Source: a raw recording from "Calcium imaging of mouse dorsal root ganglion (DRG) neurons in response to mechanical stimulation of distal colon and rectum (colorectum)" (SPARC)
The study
The authors keep mouse colorectum, spinal nerves and T12 to S1 DRGs connected ex vivo in warm Krebs solution, stimulate the colorectum mechanically (distension, mucosal shear) and then chemically, and record which DRG neurons respond and where they lie.

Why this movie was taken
It is one of many recordings made to characterise colorectal afferents across ganglia, and was not chosen for what it shows. It films the S1 DRG of a 20-week male in the zymosan group (treatment not described). VGLUT2 sensory neurons express GCaMP6f (brighter when calcium rises); only a small share of a ganglion's neurons serve the colon. The stimulus, read from the file name, is probably graded distension, 15 to 60 mmHg; onset times are not recorded. 'Lyr1' may mean a focal layer (unsure). Top: widefield fluorescence, reduced in size. Bottom: same field, aligned, each spot's rise over baseline relative to its surroundings (black none, white 5%), lightly smoothed; it hides whole-field changes, and focus shifts, movement or debris can light it up; rings or crescents when tissue shifts are probably dust. 175 frames, about 0 to 35 s (timing from this mouse's other recordings), about 0.2 s apart; one frame in 12 kept, so brief events can be missed. Scale unknown.

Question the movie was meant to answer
Do any neurons in this ganglion change calcium during the recording, and if so which, when and for how long?

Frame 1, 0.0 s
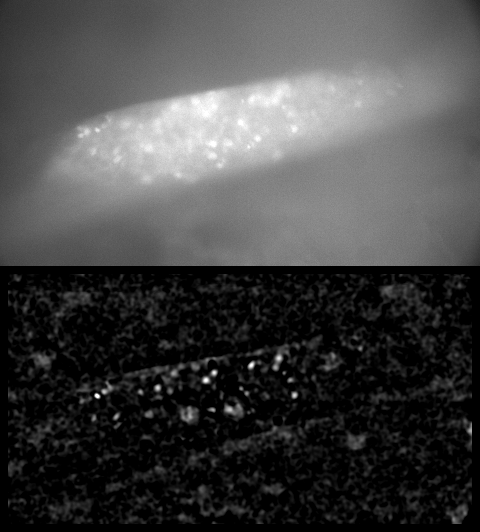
The S1 ganglion houses the cell bodies of sensory neurons, each with one axon that splits into a branch to the periphery and a branch toward the spinal cord. Some serve the colorectum, where, as known from other work, stretch opens mechanically gated channels in the endings. The resulting spikes travel up the nerve and invade the soma, opening voltage-gated calcium channels. GCaMP6f then brightens within a fraction of a second and dims as calcium is cleared, so the soma reports what its distant ending feels. The experiment asks which cells answer what is probably graded distension; few should, since most S1 neurons serve other targets.

At this moment VGLUT2 neurons crowd the ganglion's body, with fewer visible toward its tapering end, where axon bundles probably predominate. Their differing brightness probably reflects GCaMP level, depth and resting calcium, so a bright soma is not necessarily firing. About a dozen or more compact spots, many on somata, already sit above baseline, but the ganglion's margin does too, which points to a slight shift or focus difference. Some spots could be ongoing activity or early bleaching; one frame cannot separate these. No response to distension can be claimed yet; a real one should rise and fall in individual somata while neighbours stay steady.

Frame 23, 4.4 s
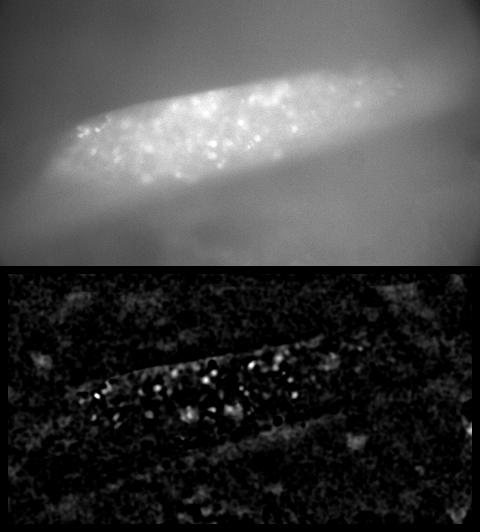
No neuron visibly starts or ends a calcium response over these 4.4 s. The same somata stay above baseline at nearly the same level in every frame, and no new cell joins them. In other work, GCaMP6f follows single bursts in sensory neurons with a rise and then a fall over about a second, so intermittent firing should have made these cells flicker. Steady tonic firing could hold calcium on a plateau, but the ganglion's margin and patches outside the tissue are just as constant, and they contain no neurons. This strengthens the earlier suspicion that most of the pattern is a fixed offset, probably a small difference in position or focus from the frames that set the baseline, rather than activity.

The ganglion therefore looks quiet at this sampling. Either distension has not begun, or the pressure is still below the threshold of any colorectal afferents in view; without onset times these cannot be separated.

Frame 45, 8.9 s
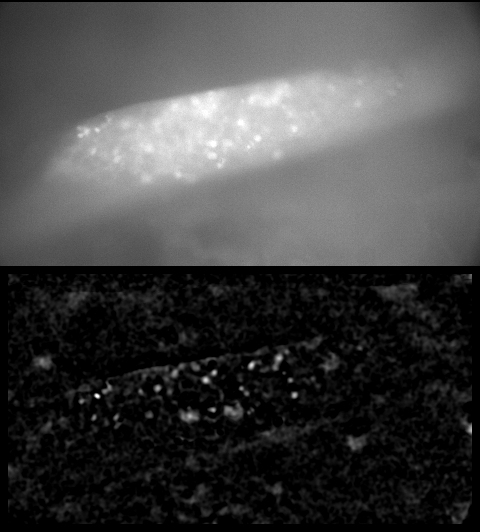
The ganglion begins to move here, and no neuron begins a calcium response. The somata that started above baseline stay level until about 6 s, then fade together, losing roughly 15% of that signal by 8.9 s. Their fade starts as the tissue makes its first small shift, between about 6.2 and 6.6 s, and the lower margin weakens with them. In other work, colorectal afferents differ in pressure threshold (PMC6513768), so a decline shared by so many cells, and by an edge without a soma's shape, is unlikely to be afferents falling silent. More probably the tissue is drifting toward the position or focus of the baseline frames; bleaching of GCaMP6f fits less well, since the same cells were level for six seconds. Thin lines among the somata, where moving tissue would pass behind dust, fit a small shift. So the offset I called fixed is now shrinking.

The ganglion is still tied to the colorectum, so the start of distension could have tugged it, but that is a guess. A few somata firing steadily and adapting could hide within this decline, though none departs clearly from its neighbours.

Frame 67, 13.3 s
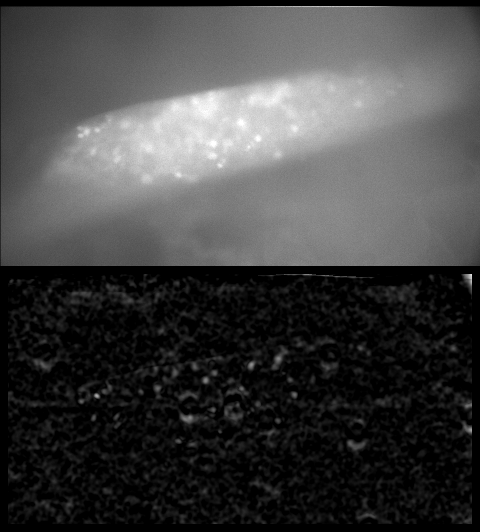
The ganglion moves faster here, and no neuron shows a convincing calcium response. The somata above baseline keep sinking slowly to about 70% of their starting level by 12.3 s, then drop to about half by 13.3 s as the tissue shifts by roughly one soma width in all. Rings and crescents now mark dust against displaced tissue. GCaMP6f can fall that fast when firing stops, but so many neurons falling silent exactly as the ganglion shifts is unlikely; the move has more probably brought it closer to its baseline position or focus. The slow fade and this faster step are therefore probably one process.

Between about 12.1 and 12.9 s a blurred, rounded shadow sweeps across the ganglion and out over the bath, dimming each place for only a frame or two. It is larger than any soma and crosses tissue and bath alike, so it is probably a gas bubble or debris carried in the Krebs above the ganglion, not calcium falling in neurons.

By 13.3 s a round soma and a compact spot near the lower margin have become faintly visible, rising with the move. Distension could have tugged the tissue through its nerve, but handling or Krebs flow could do the same.

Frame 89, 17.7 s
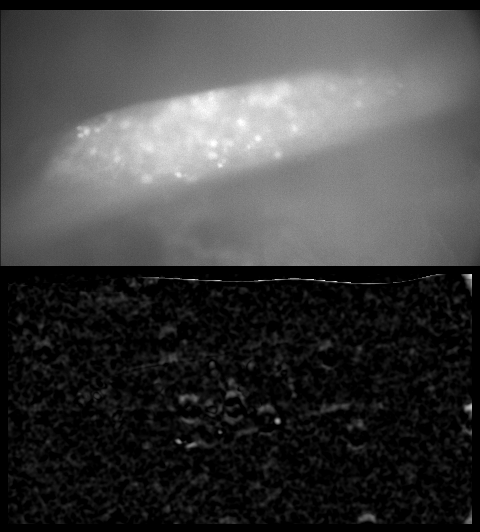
A round soma along the ganglion's lower margin now rises clearly above baseline, together with a compact spot and a streak farther along the same edge, while somata nearer the upper margin and at the blunt end fade. The round soma climbs from under 1% at 13.3 s to about 1.6% by 15.5 s and nearly 2% by 17.7 s, so its rise slows but does not stop. Sustained firing in a slowly adapting afferent could build calcium up like this, which makes the cell a candidate for a distension response.

Motion is the likelier cause. The tissue keeps drifting, as the alignment shift grows from about one to one and a half soma widths, and the signal climbs in step with it. In the fluorescence the soma also becomes narrower and more compact without gaining total light, as a cell does when it comes into focus; extra calcium should add light without shrinking the soma. The compact spot, the streak and a smaller spot between them and the soma brighten over the same seconds, although the streak is not soma-shaped. A slight tilt could bring this margin into focus while the other side blurs. A decline in the round soma while the drift stays steady would favour calcium.

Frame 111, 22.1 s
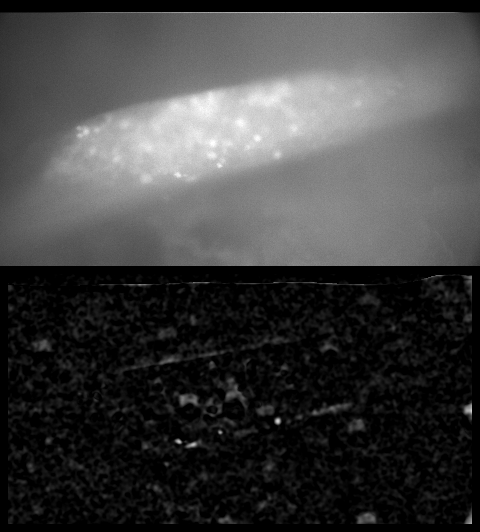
The round lower-margin soma takes another step up as the ganglion moves, and no other neuron clearly begins a response. It holds near 1.9% until about 19.3 s, rises to about 2.6% by 20.5 s, then stays level to 22.1 s. The ganglion makes its own small move at about 19.4 s: the alignment shifts, dust crescents change into filled patches, and the upper margin sharpens into a thin line that then persists. A soma whose signal steps with the tissue and rests when the tissue rests is better explained by focus than by firing. A pressure step could move the ganglion and recruit an afferent at the same instant, so timing alone does not exclude calcium.

The neighbours help to separate these. The streak and the smaller spot on the same margin step up together with the soma, and the soma narrows again without gaining total light, while somata farther from this margin broaden and lose contrast. Calcium entry into one neuron would not sharpen its neighbours and blur others. A tilt or uneven focus change across the ganglion accounts for all of them, including the brightening edges. The round soma has not declined, so a small calcium signal could still hide beneath the focus change.

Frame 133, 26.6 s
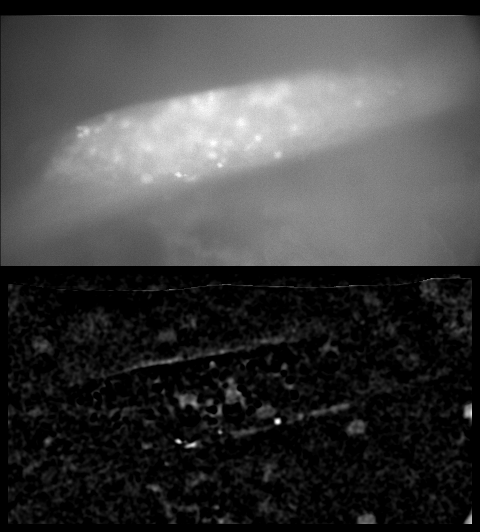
The round lower-margin soma steps up again with the tissue, and no other neuron visibly starts a response. It stays level near 2.6% while the ganglion is almost still, then climbs to about 3.5% as the ganglion shifts once more, mostly between 25.7 and 26.6 s. Over the same second both margins strengthen, and several bright somata elsewhere, including some at the blunt end, darken relative to their surroundings. So many cells losing contrast at once as the edges change is better explained by defocus or misregistration than by calcium falling in all of them. The brief dimming at about 25.3 s takes in bath and tissue together, so it is not neuronal either.

The round soma brightens while the others dim, but the streak on its margin brightens with it and the smaller spot between them keeps its raised level. That fits one side of the ganglion moving into focus as the rest moves out. Stepwise recruitment by rising pressure would look similar in one cell, since afferent firing grows with distension, but it would not explain the shared changes. A colorectal response remains possible but unproven.

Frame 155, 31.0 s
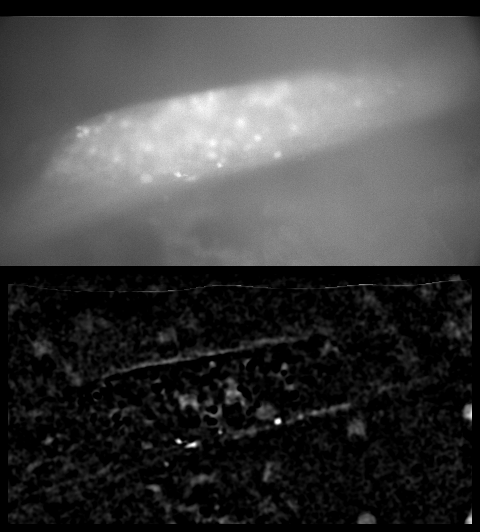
No neuron visibly starts or ends a calcium response over these 4.4 s. The round lower-margin soma holds near 3.5%, level since its last step at about 26 s, and the ganglion itself is now almost still. The signal stopping its climb when the tissue stops is what a lasting focus change predicts. A slowly adapting afferent at constant pressure could also hold calcium this level, or GCaMP6f could be near saturation, although the usual sag of an adapting afferent is absent. Its flat top in the difference image is partly the display ceiling, but the soma is just as steady in the fluorescence. The streak and both ganglion margins persist equally, and neither has a soma's shape, so steadiness does not separate calcium from a lasting displacement.

The somata that lost contrast by 26.6 s do not recover it, which suggests that the ganglion has settled in its new position rather than swinging back. The rest of the ganglion still looks unresponsive at this sampling, and a response to distension remains unproven.

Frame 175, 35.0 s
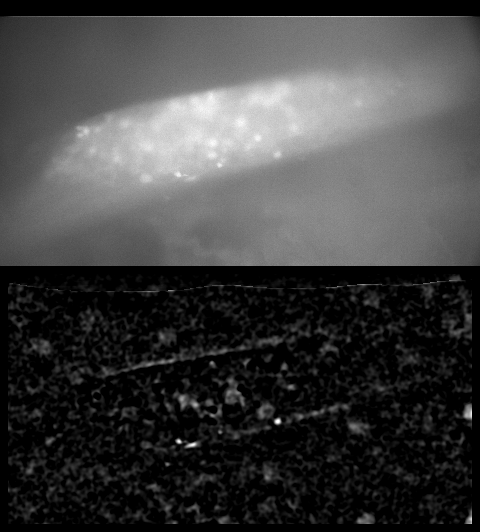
No neuron visibly starts or ends a calcium response in these last four seconds. The round lower-margin soma stays at its raised level to the end, about 22 s after it began to rise, while the streak, both margins and the tissue's position persist too. The finer grain at 35.0 s covers tissue and bath alike, so it is not neuronal; the smoothing probably has fewer frames to average at the end.

The compact spot beside the streak is small, irregular and continuous with a thin tail, so it may be debris or a fibre rather than a cell body. The round soma remains the only plausible neuron among the structures that brightened.

Its rise came in steps with the tissue's displacement, it narrowed without gaining total light, and it has not declined since the tissue came to rest. A change of focus therefore explains it better than a slowly adapting afferent. The recording shows no convincing calcium response. S1 neurons serving the colorectum could be few, out of focus, below threshold or unstimulated, and brief events could fall between the sampled frames.

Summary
DRG neurons relay signals from distant endings. Colorectal stretch should evoke spikes that travel up the nerve, invade the soma and let calcium in, brightening GCaMP6f in the few S1 neurons that serve the colon. Here VGLUT2 neurons crowd the ganglion's body but show no convincing response over 35 s.

From 0 to about 6 s many somata sit above baseline together with the ganglion's margin, level and unchanging. Once the ganglion starts to move, at about 6.4 s, they fade together, slowly at first, to about half by 13.3 s and almost to nothing by 21 s, which fits an offset in position or focus better than firing. The ganglion shifts fastest at about 12.3 to 13.7 s, while a shadow, probably a bubble or debris, crosses the field. A round soma, a streak and two small spots on the lower margin then brighten stepwise with each further displacement, at about 19.4 and 25.8 s among others, and level off when the tissue stops. Other somata lose contrast and do not regain it.

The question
The movie answers only partly. No neuron shows a clear calcium rise and fall. Added to the frames as a test, half-second transients of 5% were always found and those of 3% usually missed. Single spikes give little more than 3% in other work (PMC6513768), so they could escape.

The round soma is a weak candidate: it begins to rise at about 12.5 s, steps up to about 3.5% by 26.6 s and stays there to 35.0 s. Its signal follows the displacement closely, and in the raw images it narrows by about 30% without gaining total light while other somata blur. That makes refocusing much the likelier cause. The same spot lights up with the same kind of displacement in the other distension recording of this ganglion, but not in its shear recordings, where the tissue barely moves. In one of those, a soma at the tapering end flares repeatedly for one to three seconds; this is what firing looks like here, and that soma shows no such flare in this movie. Missing stimulus times, motion and sparse sampling still prevent calling the ganglion unresponsive.

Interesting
1. The ganglion moves at about 6.4, 12.5, 19.4 and 25.8 s, six to seven seconds apart, with smaller drift between. The other distension recording of this ganglion steps at about 5, 11.4, 17.9 and 24.3 s; its shear recordings show no such staircase. A published protocol for this preparation used four pressures of 5 s each (PMC6513768), so the moves probably mark pressure steps tugging the ganglion through its nerve. Confidence is moderate. Recording pressure alongside, then repeating with the nerve slackened, would test this.

2. Tiny, very bright spots cluster at the blunt end, and another has a tail on the lower margin. They look smaller than most somata and could be autofluorescent macrophages, injured neurons or debris. Confidence is low. Imaging at a calcium-independent wavelength, then staining for Iba1 and neuronal markers, would separate these.

3. If distension itself shifts focus, this preparation could both create false plateaus and hide small true responses exactly when afferents should fire. Confidence is moderate for the false plateaus and low for hidden responses. Volumetric imaging with a calcium-insensitive reference label would separate focus from calcium, and nerve block should abolish only the calcium part.

